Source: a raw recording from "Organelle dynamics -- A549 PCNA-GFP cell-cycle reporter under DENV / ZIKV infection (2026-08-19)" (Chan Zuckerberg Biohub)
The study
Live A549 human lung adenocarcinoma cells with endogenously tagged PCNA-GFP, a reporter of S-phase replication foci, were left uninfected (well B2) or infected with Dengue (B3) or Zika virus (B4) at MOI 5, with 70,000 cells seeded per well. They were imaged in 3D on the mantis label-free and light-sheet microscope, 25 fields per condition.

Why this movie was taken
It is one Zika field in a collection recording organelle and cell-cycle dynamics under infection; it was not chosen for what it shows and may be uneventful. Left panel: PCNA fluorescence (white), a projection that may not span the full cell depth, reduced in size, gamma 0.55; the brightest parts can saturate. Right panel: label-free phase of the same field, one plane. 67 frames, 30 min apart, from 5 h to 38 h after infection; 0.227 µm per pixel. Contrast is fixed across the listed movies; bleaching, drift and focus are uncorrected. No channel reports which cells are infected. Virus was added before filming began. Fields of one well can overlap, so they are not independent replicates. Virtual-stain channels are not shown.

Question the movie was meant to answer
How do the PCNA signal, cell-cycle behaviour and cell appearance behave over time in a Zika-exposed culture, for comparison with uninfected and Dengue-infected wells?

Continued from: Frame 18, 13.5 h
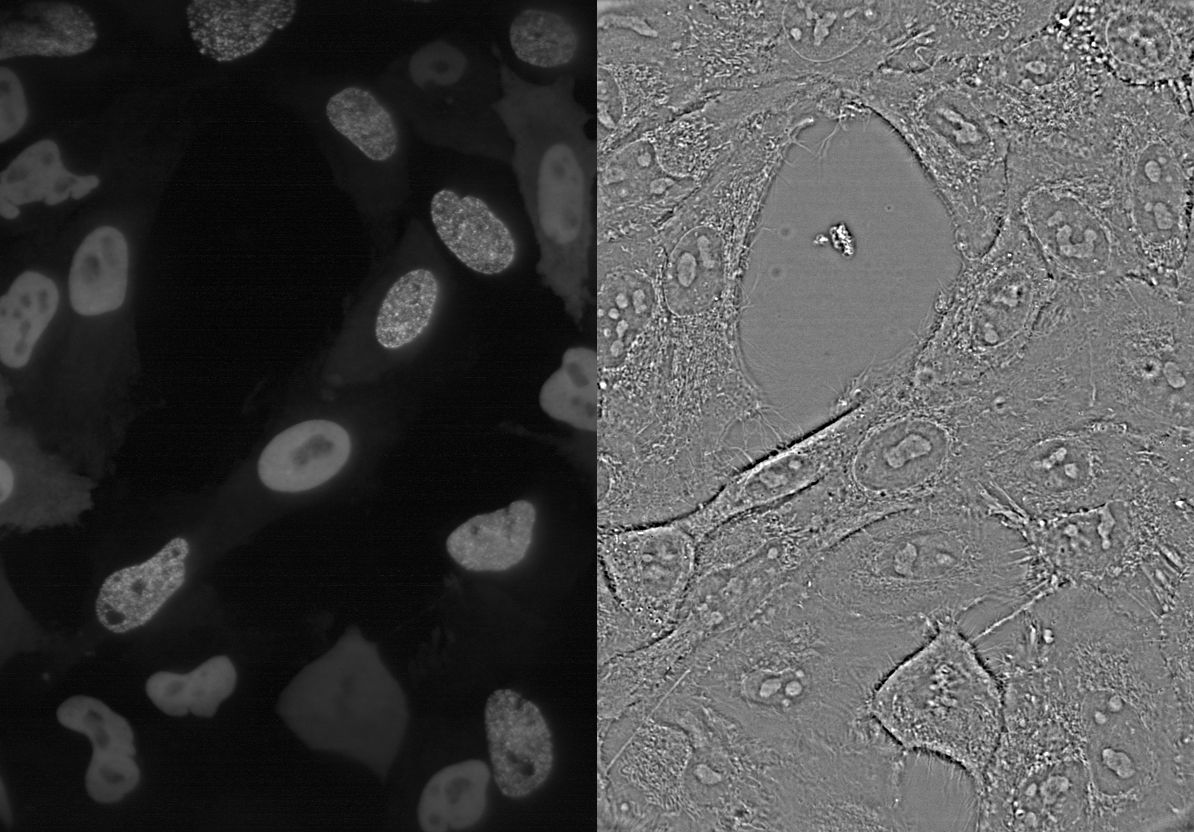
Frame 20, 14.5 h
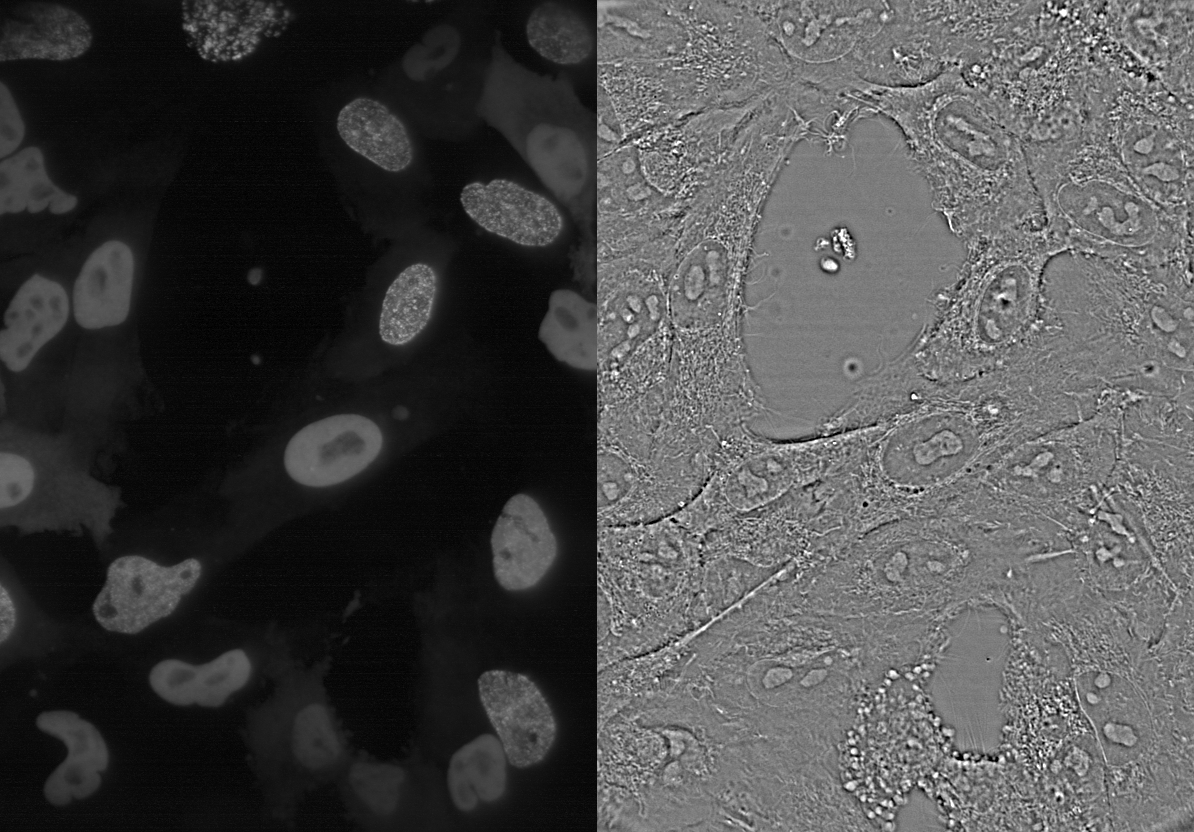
The cell in prometaphase at 13.5 h completes division: chromosome segregation and furrowing fall within one frame interval, leaving two rounded daughters joined at a narrow waist by 14 h. By 14.5 h both have flattened and moved apart on either side of bare substrate. PCNA is concentrating in a faint nucleus in each, although the second is less distinct, so nuclear envelopes have probably re-formed and resumed import. The daughters' many round, bright granules or blebs probably reflect membrane remodelling during respreading. Nuclear re-formation argues against death, but later frames must show whether the granules clear.

Two replicating nuclei now carry weaker foci. The wedge-shaped nucleus loses a little more contrast but keeps a fine mottle, and the elongated nucleus that entered S around 9.5 h drops by about a third at 14 h while its overall PCNA also dims. Neither becomes smooth, so slower or more dispersed replication is as likely as S-phase exit. At the top border, foci become coarse and sparse, consistent with late S. Exposure has not prevented this cell from dividing.

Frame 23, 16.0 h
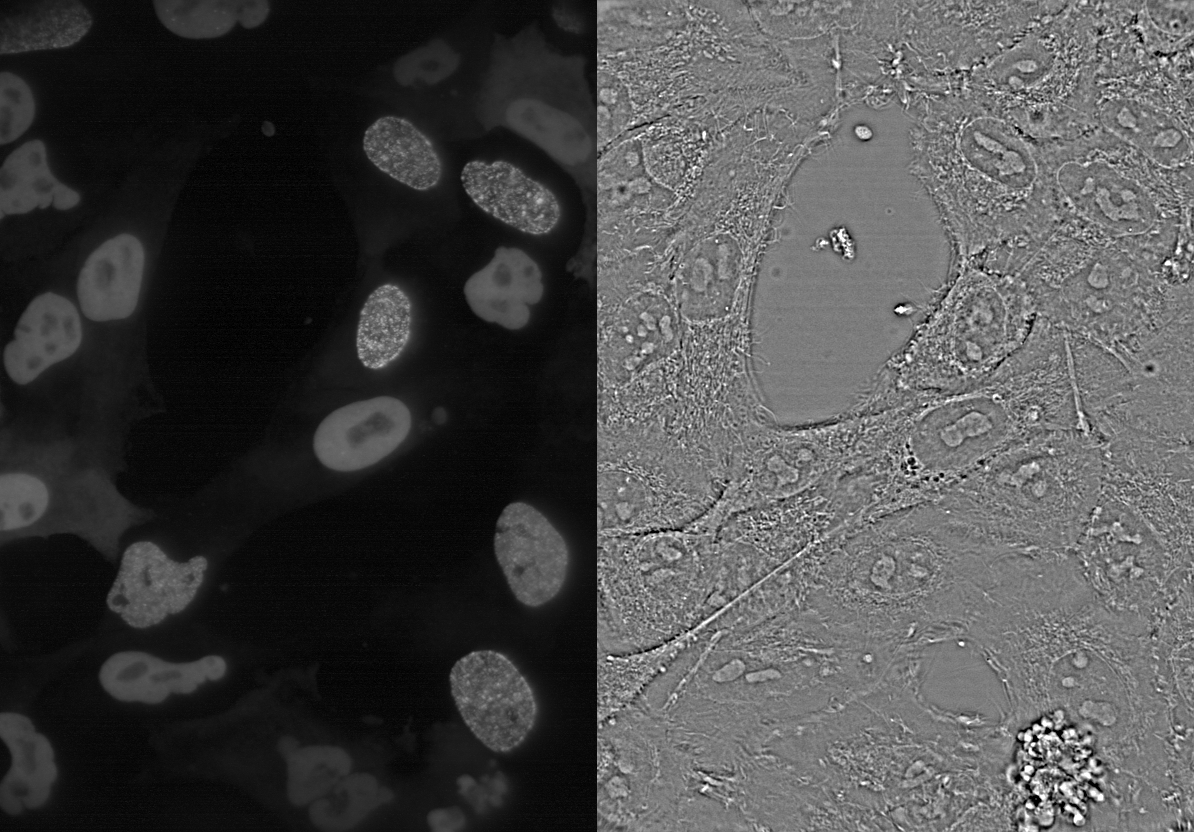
A cell beside the new daughters dies, the first clear death in this field. Its smooth-PCNA nucleus is intact at 15 h. By 15.5 h the nucleus has narrowed while the cell contracts into a cluster of bright blebs in phase, and by 16 h PCNA is split among dim fragments. This order resembles apoptosis, in which caspases drive actomyosin blebbing and nuclear breakdown. Zika does not always kill A549 cells: in one low-dose study, loss of the RNA sensor RIG-I was what let the virus cause marked apoptosis (PMC7349056). One death of unknown infection status cannot be assigned to virus. The neighbouring replicating nucleus rounds out as this cell shrinks, probably relieved of crowding.

The daughters survive so far. Their granules clear by 15 h, supporting respreading rather than injury, and both keep faint, lobed nuclei with smooth PCNA, pressed together by 16 h, as expected in G1.

At the top border, coarse foci last until 15.5 h, then give way to smooth PCNA at 16 h, probably late S to G2, though the nucleus is cut off. The cells along the gap's far side remain punctate, and the elongated and wedge-shaped nuclei keep weak mottling, so neither has clearly left S phase.

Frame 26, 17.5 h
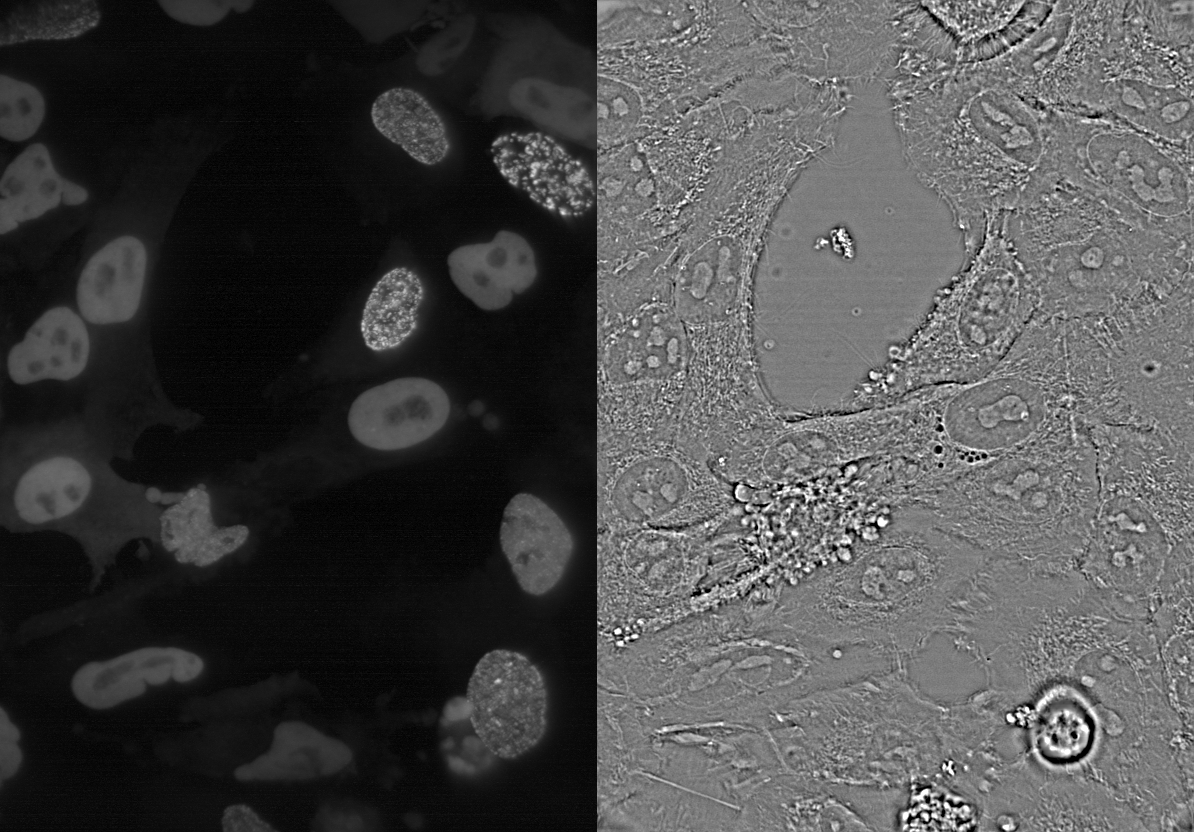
A second labelled cell is probably starting to die, and it has not visibly finished S phase. This is the elongated-nucleus cell below the gap, which began replicating at about 9.5 h. Its nucleus, now broad and lobed, keeps weakly mottled PCNA until 17 h; by 17.5 h it shrinks and crumples, PCNA-containing bodies appear beside it, and the cytoplasm erupts into blebs. Mitosis is unlikely because PCNA stays concentrated in the nucleus, but recovery is possible. The first dying cell collapses from blebs into a smooth, refractile sphere by 17 h, perhaps late apoptosis moving into secondary necrosis.

A third cell follows. Blebs erupt over the two new daughters at 17 h, and by 17.5 h only one of their paired nuclei remains beside a blebbing body with dim PCNA, so one daughter is probably dying about 3.5 h after its birth. Clustered deaths could reflect Zika, but stress or chance remain possible.

Replication continues. The nucleus at the right edge replaces fine foci with larger, brighter, separated ones, suggesting late S, while its neighbour stays finer. At the top border, a cell rounds up on radiating retraction fibres by 17.5 h, probably entering mitosis. The bright oval nucleus remains smooth.

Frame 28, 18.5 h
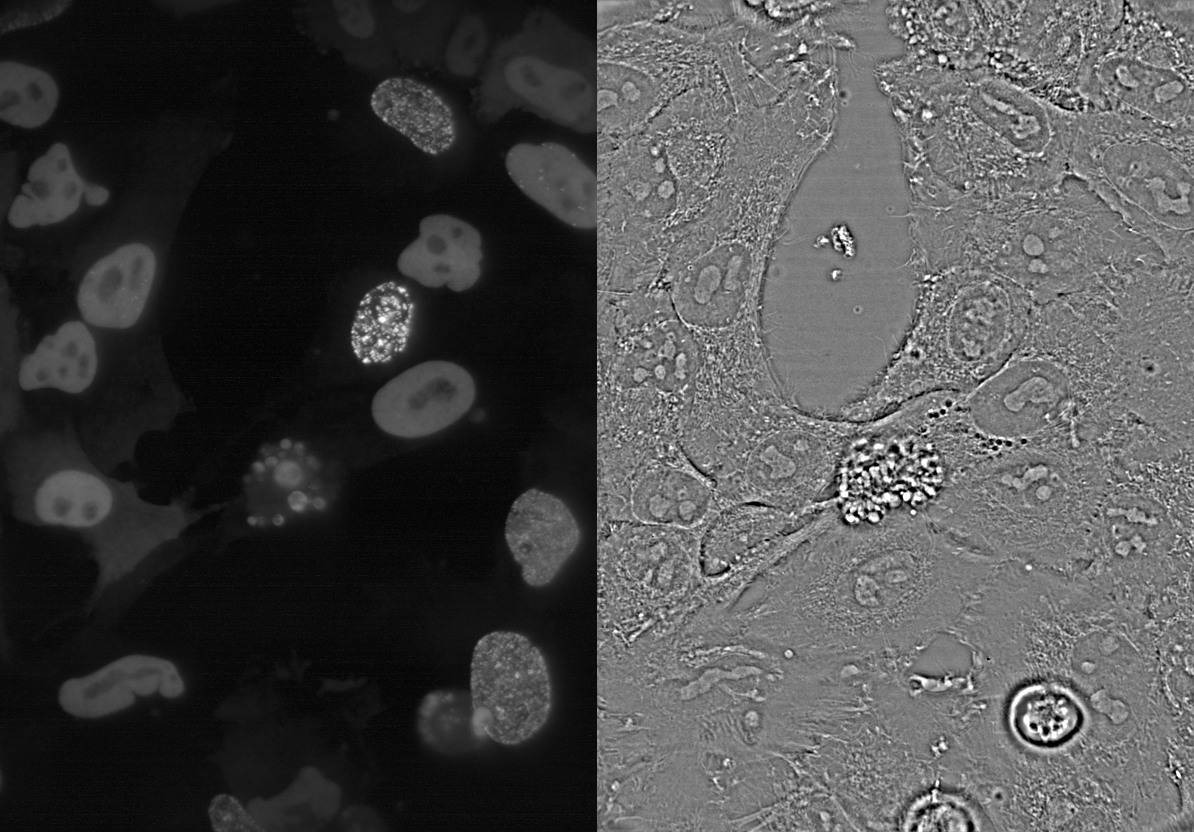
The cell below the gap is now clearly dying. By 18 h its crumpled nucleus has broken into several PCNA-containing bodies, and by 18.5 h these are smaller, rounder and scattered through a compact mass of blebs still tethered by a thin strand. This fits apoptotic nuclear fragmentation and rules out the recovery I left open. The blebbing cell at the lower border has rounded into a refractile body with dim PCNA by 18.5 h, much as the first dying cell did, so it is probably a third death, that of one daughter; the other's single nucleus stays smooth and intact beside it. A Zika contribution is plausible but still unproven.

Neighbouring cells keep cycling. The right-edge nucleus reduces its foci to fewer, separated, often peripheral clusters at 18 h, then to a few specks in a restored diffuse pool, so it leaves S for G2 about 13 h after its first foci. The nucleus beside the gap trades fine foci for coarse rim and interior clusters, probably late S. The wedge-shaped nucleus becomes somewhat more punctate again, so it is probably still replicating.

The gap narrows as the cells on that flank spread. The rounded top-border cell's fate is unresolved.

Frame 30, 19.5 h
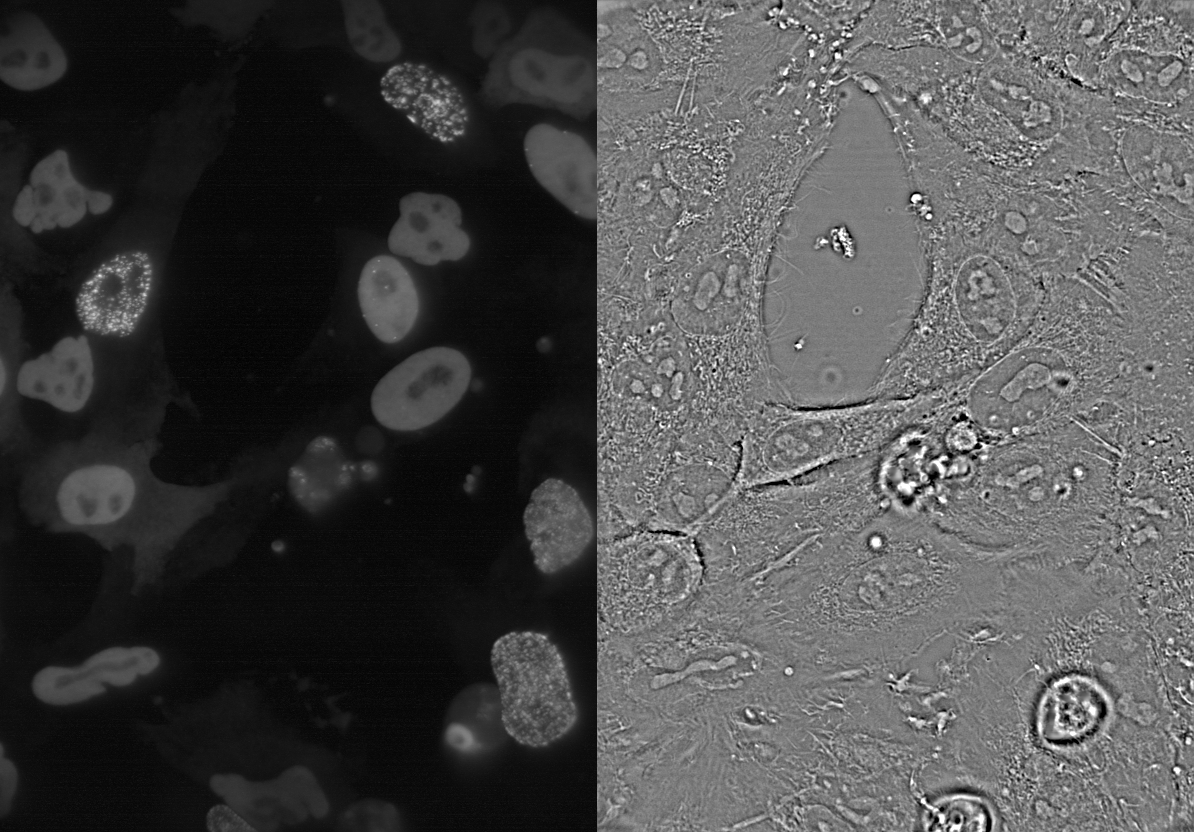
The replicating cell on the gap's right flank finishes S phase. Its PCNA condenses from many coarse clusters at 18.5 h into fewer, larger and brighter ones at 19 h, then returns by 19.5 h to a smooth pool with a few specks, as expected when the last large, late-replicating domains finish and clamps unload into G2. This cell showed its first clear foci at 7 h, so its S phase lasted roughly 12.5 h.

Across the gap, a cell goes the other way: its almost smooth nucleus gains fine specks at 19 h and is full of bright foci by 19.5 h, so it was in late G1. The upper nucleus has coarse, bright, separated foci and is probably nearing late S, while the right-edge nucleus loses its last specks, supporting G2. The wedge-shaped nucleus holds its regained fine foci, so replication there is unusually long rather than finished.

The apoptotic cell sheds PCNA-containing fragments and loses its tether, while spreading cells seal the gap's upper neck. Cycling and death continue side by side.

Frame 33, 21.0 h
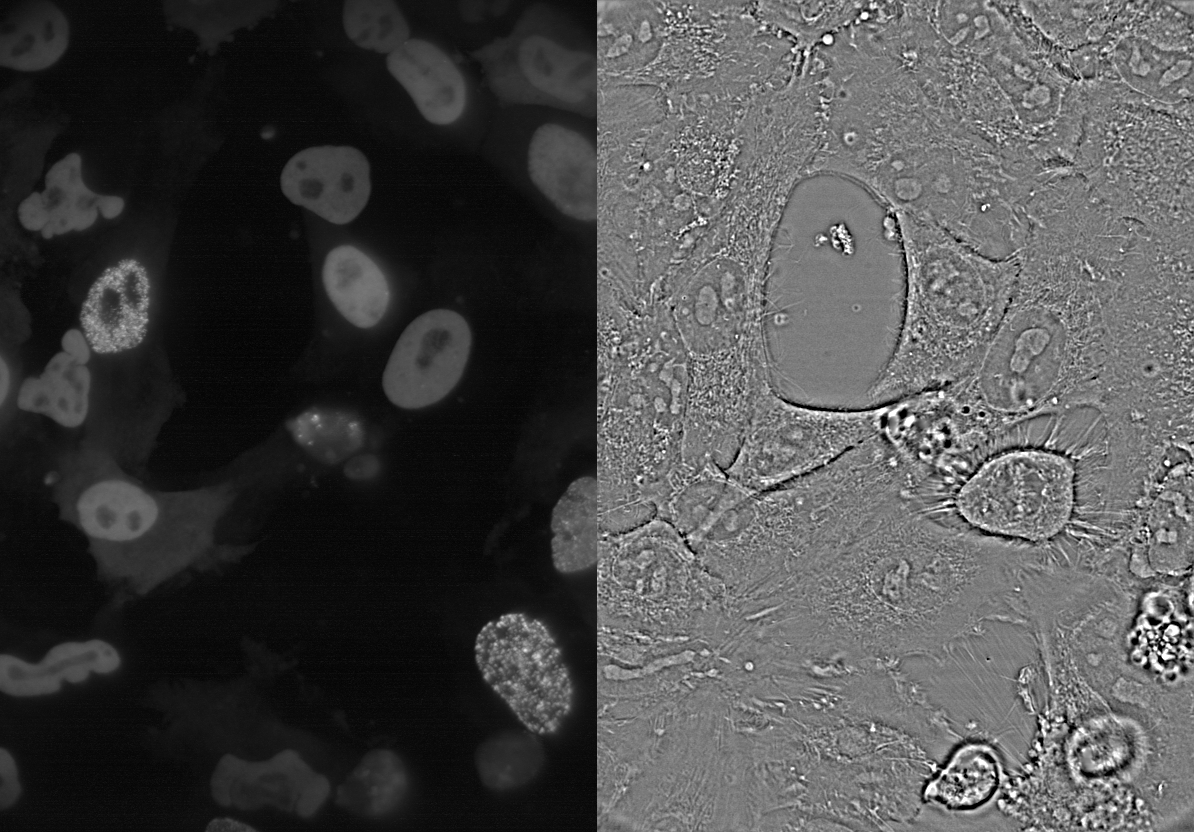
The upper cell finishes DNA replication and probably enters G2: its many PCNA foci become fewer and larger by 20 h, sparse and bright by 20.5 h, and smooth by 21 h. Its first foci appeared at 7.5 h, so its S phase took about 13.5 h, close to that of its neighbours. The cell on the gap's right flank loses its last specks by 20.5 h, supporting its own S-to-G2 transition. The lower-right nucleus acquires coarser foci, the wedge-shaped one above it keeps fine foci, and the one across the gap stays densely punctate, so all three are still replicating.

The lobed cell above the gap crawls toward its upper end, and its nucleus smooths out as the neck closes, perhaps as local compression eases. Beside the apoptotic remains, an unlabelled cell flat at 20.5 h has rounded onto retraction fibres by 21 h; mitosis and pre-death contraction are both possible. At the right edge, another cell without obvious PCNA erupts into blebs from 20.5 h, a probable fourth death. Whether Zika drives it remains unknown.

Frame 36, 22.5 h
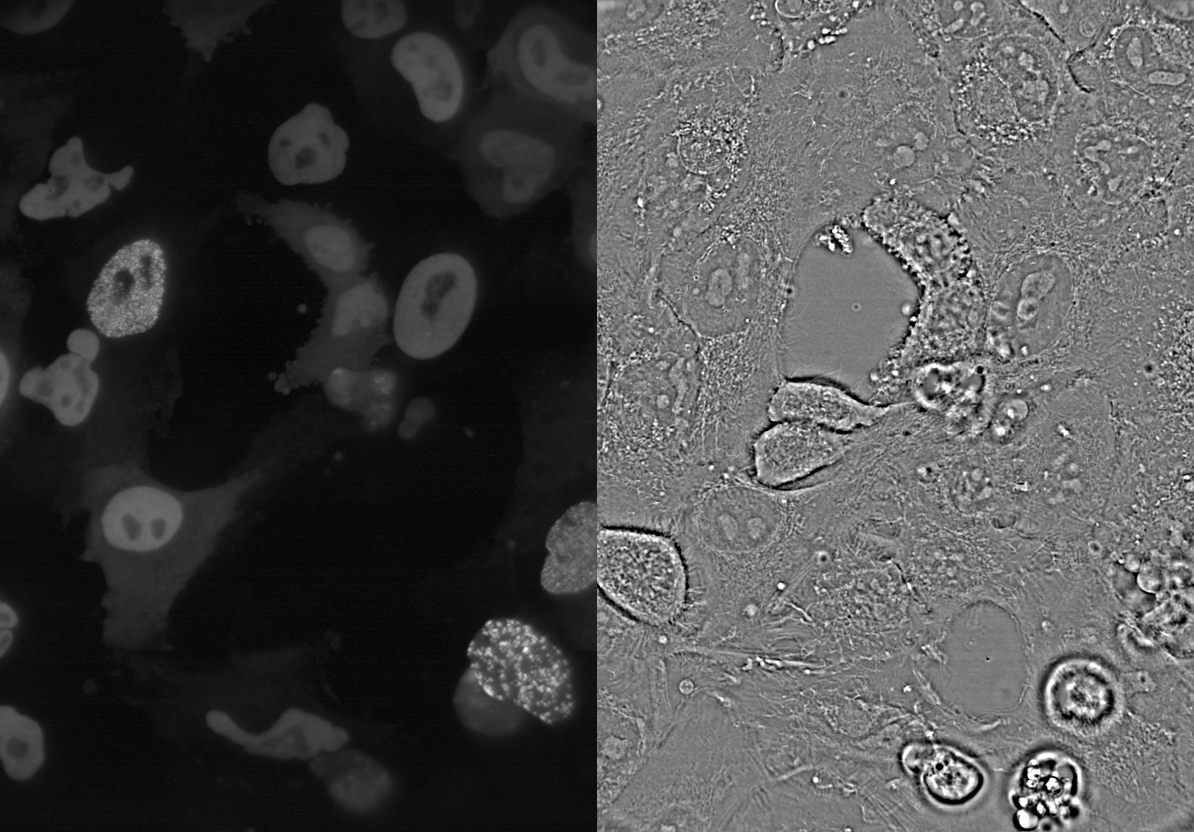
Mitosis now dominates the field. The bright, smooth cell on the gap's right flank was indeed in G2: by 21.5 h it has rounded, and PCNA, freed by nuclear-envelope breakdown, fills the cell except for a dark bar, probably the metaphase chromosome plate. By 22 h two daughters have separated, with PCNA re-entering their nuclei; by 22.5 h both spread along the gap with ragged, blebby margins and stronger nuclear PCNA. Its G2 therefore lasted about 2 h.

Near the upper right, a second labelled cell rounds by 21.5 h and respreads with a re-formed nucleus, although its sister is unclear; it is probably the right-edge cell that finished S phase at 18.5 h, giving a G2 of about 3 h. At least three unlabelled cells also divide: the one rounded at 21 h reflattens as two cells, a neighbour below it rounds on retraction fibres at 22 h and is flat as a pair by 22.5-23 h, and another below the gap becomes two adjoining bodies.

Meanwhile, the lower-right nucleus acquires fewer, brighter foci, suggesting later S phase. Another lower-border cell collapses into blebs, a probable fifth death, so division and death still coexist without known infection status.

